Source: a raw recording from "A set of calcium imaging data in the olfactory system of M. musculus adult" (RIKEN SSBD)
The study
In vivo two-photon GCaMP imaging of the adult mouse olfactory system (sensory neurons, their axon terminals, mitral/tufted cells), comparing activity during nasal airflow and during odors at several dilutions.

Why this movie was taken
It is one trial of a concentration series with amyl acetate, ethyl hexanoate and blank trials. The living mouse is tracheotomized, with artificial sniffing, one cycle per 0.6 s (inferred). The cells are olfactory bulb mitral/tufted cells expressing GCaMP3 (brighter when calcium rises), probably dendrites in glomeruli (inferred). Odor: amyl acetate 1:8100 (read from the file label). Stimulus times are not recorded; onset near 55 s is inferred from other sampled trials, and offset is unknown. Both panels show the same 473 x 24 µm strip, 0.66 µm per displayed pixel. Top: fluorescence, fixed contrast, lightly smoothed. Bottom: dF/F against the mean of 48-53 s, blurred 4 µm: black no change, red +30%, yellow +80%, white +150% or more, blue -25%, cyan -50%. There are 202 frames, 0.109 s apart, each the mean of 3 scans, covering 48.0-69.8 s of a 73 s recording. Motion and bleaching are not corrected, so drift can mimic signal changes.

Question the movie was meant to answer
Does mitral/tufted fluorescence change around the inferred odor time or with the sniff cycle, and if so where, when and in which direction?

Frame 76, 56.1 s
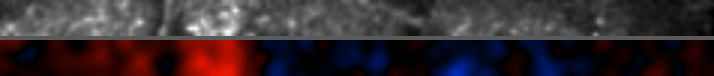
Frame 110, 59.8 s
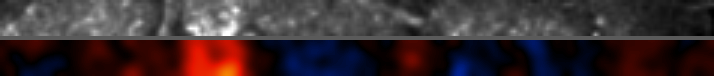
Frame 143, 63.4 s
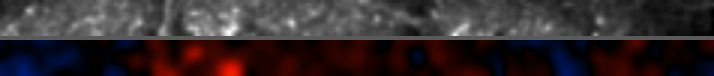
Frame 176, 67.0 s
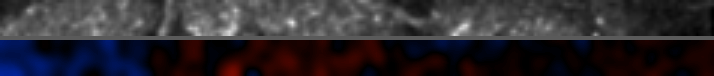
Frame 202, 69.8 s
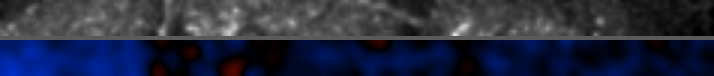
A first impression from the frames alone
The response shifts from the whole patch to two persistent spots, leaving a hollow centre. At 56.7-57.3 s the whole patch is raised and its lower centre is among the strongest parts. By 59.2-61.7 s the centre is the weakest part, while one spot near the first-gap side and another at the opposite side stay high. The kymograph shows one end of the sampled line staying well raised for seconds after the other end has returned near baseline. Both spots remain faintly positive at 69.8 s. One decay rate across the patch would keep the pattern fixed. Dendrites of sister mitral or tufted cells with different adaptation, two cell types sharing a glomerulus, or two adjoining glomeruli could produce the split. The spots coincide with bright puncta, so small drift or slow calcium clearance must be excluded.

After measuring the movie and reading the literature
Two spots in one patch outlast its centre
In a smell-processing area of one mouse's brain, one patch lights up as a whole after an odor, but two small spots in it outlast the centre in 3 of 4 odor trials (only one spot clearly does in the fourth) and in none of 1 no-odor trial, as expected if some nerve-cell branches there respond longer than their neighbours, though no branch was traced.

A glomerulus gathers the dendritic tufts of several mitral and tufted cells. Here one patch, presumed to be a glomerulus, shows at least two time courses. Cell identity, glomerular borders and odor offset could not be tested.

With amyl acetate 1:8100 the patch rises together at about 56.0 s. Its centre then fades, last above half maximum at 60.3 s, while two spots 4-8 µm across last until about 65.7 s. At 62-66 s they exceed the centre by 0.66-0.74 dF/F; the pre-odor maximum was 0.11. The spots were high from the start, so the centre fades rather than activity shifting. A weaker third peak at the strip's edge is also present. Drift is under 0.35 px; averaging and blurring cannot produce this.

Both spots occur within 3 px in 3 of 4 odor trials counting this one, and in 0 of 1 blank. In the fourth, ethyl hexanoate 1:100, only the right spot qualifies and is barely above baseline. Late bright points also appear in a neighbouring area in the ethyl hexanoate trials, so they are not unique to this patch.

The main dull rival is slow calcium clearance in thick processes. It fits amyl acetate 1:8100 alone fairly well, but no single clearance time fits the four odor trials. The spots fall from 80% to 40% of peak in 0.8-1.0 s for ethyl hexanoate 1:100 and 2.5-3.0 s for amyl acetate 1:8100. Suppression after the former shortens its fall, so part of the tail may still be clearance. Allowing for the clearance time measured in ethyl hexanoate 1:100, the spots need a drive of 0.73-0.85 at 62-64 s, the centre 0.07. Sniff-rate ripple was no help: the blank shows about as much.

I infer, at about 60%, persistent activity in branches of one or a few output cells, amid tufts that adapt or are suppressed. Seen are the places and time courses; the cause is untested. Another cell class, compartments of the same cells, or unseen z motion remain.

Sister cells of one glomerulus are known to differ in timing: superficial tufted somata vary in response duration (PMC6597857), and M72 sister cells vary for most ligands but not the strongest (PMC5890244). What may be new is only the view of seconds-long persistence at fixed spots inside a presumed tuft, from single trials in one mouse. The source paper was not available. Repeats with stimulus and sniff traces, a z-stack and tracing of the spots to their somata would settle it.

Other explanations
1. Slow calcium clearance in thick processes as the whole cause (about 0.10). For: in Aa 1:8100 a slow copy of the centre (tau 3.8-4.0 s) raises R2 from 0.42-0.47 to 0.80, in Aa 1:2700 right spot from 0.52 to 0.80. Against: no shared tau works; the best single tau for 4 odor trials is 0.01 s (left) and 0.20 s (right), with R2 0.27 and 0.46 in Aa 1:8100. The 80%-to-40% fall takes 0.8 and 1.0 s in Ehx 1:100, but 2.5 and 3.0 s in Aa 1:8100, 1.9 and 3.2 s in Aa 1:2700, 1.2 and 1.7 s in Ehx 1:300. Caveat: the Ehx 1:100 fall runs into suppression below baseline, which shortens a percent-of-peak fall; clearance may still lengthen the tails.

2. Another labelled cell class, such as external tufted cells (about 0.15). Size permits it; no anatomy.

3. Two adjoining glomeruli (about 0.05). Both spots share one time course from opposite sides of a patch that rises together.

4. Local suppression or adaptation of the centre rather than special spots (about 0.05 as separate; mostly part of the best explanation). The centre goes to -0.26 after Ehx 1:300 while the spots are near +0.3. Not separable here.

5. Drift or focus (about 0.03). Registered; blank lacks spots. Odor-locked z motion cannot be tested with one plane.

6. Blur, averaging, clipping or normalization (about 0.02). The 3-scan mean (0.109 s) and 4 µm blur cannot create seconds-long differences at fixed spots; raw differences and the never-clipped left spot show them. The 24 µm crop does hide what lies outside and cuts the right spot.

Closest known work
Nearest opened: PMC6597857 (Short & Wachowiak 2019; passages). Artificial inhalation, two-photon; sister superficial tufted cells of one mouse glomerulus differ in rise time and duration. Same: several output time courses per glomerulus. Differs: somata, single-inhalation averages. Left as new: fixed spots inside a presumed tuft that outlast the rest by seconds.

PMC5890244 (Arneodo 2018; passages): sister M72 cells diverse for most ligands, alike for the strongest ligand across concentrations. Differs: spikes, awake, first sniff; ligand affinity, not concentration, sets uniformity.

PMC8474650 (passages): adaptation of mitral/tufted output differs between glomeruli, not within.

PMC8059884 (passages): varied glutamate drive per glomerulus matches postsynaptic calcium; whole-glomerulus ROIs.

PMC8270923 (passages): two axon subgroups within single Xenopus glomeruli; presynaptic.

PMC3610170, PMC3578271, PMC6175855, PMC13646270 (passages): related glomerular, juxtaglomerular or output-cell signals; no within-tuft split in the passages read.

Dhawale 2010 (PMC3208311) and PMC3607817 (intended as Kikuta 2013, id unverified): not openable.

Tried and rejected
One shared clearance time: tested over 4 odor trials and rejected. Scaling of a single time course: rejected in the amyl acetate trials, nearly adequate in Ehx 1:100 (R2 0.94-0.97). Sniff ripple as evidence of drive: dropped, as the blank is similar. An earlier fall-time measure (5.6-6.3 s in Aa 1:8100) is replaced, because it relied on a late rebound above threshold; the robust fall is 2.5-3.0 s. Exponential tail fits had errors comparable to or larger than the values in Aa 1:8100 and Ehx 1:300. One cell or two: fast residuals are correlated for all ROI pairs (0.51-0.82), so cannot say. PMC3607715 was an unrelated paper.

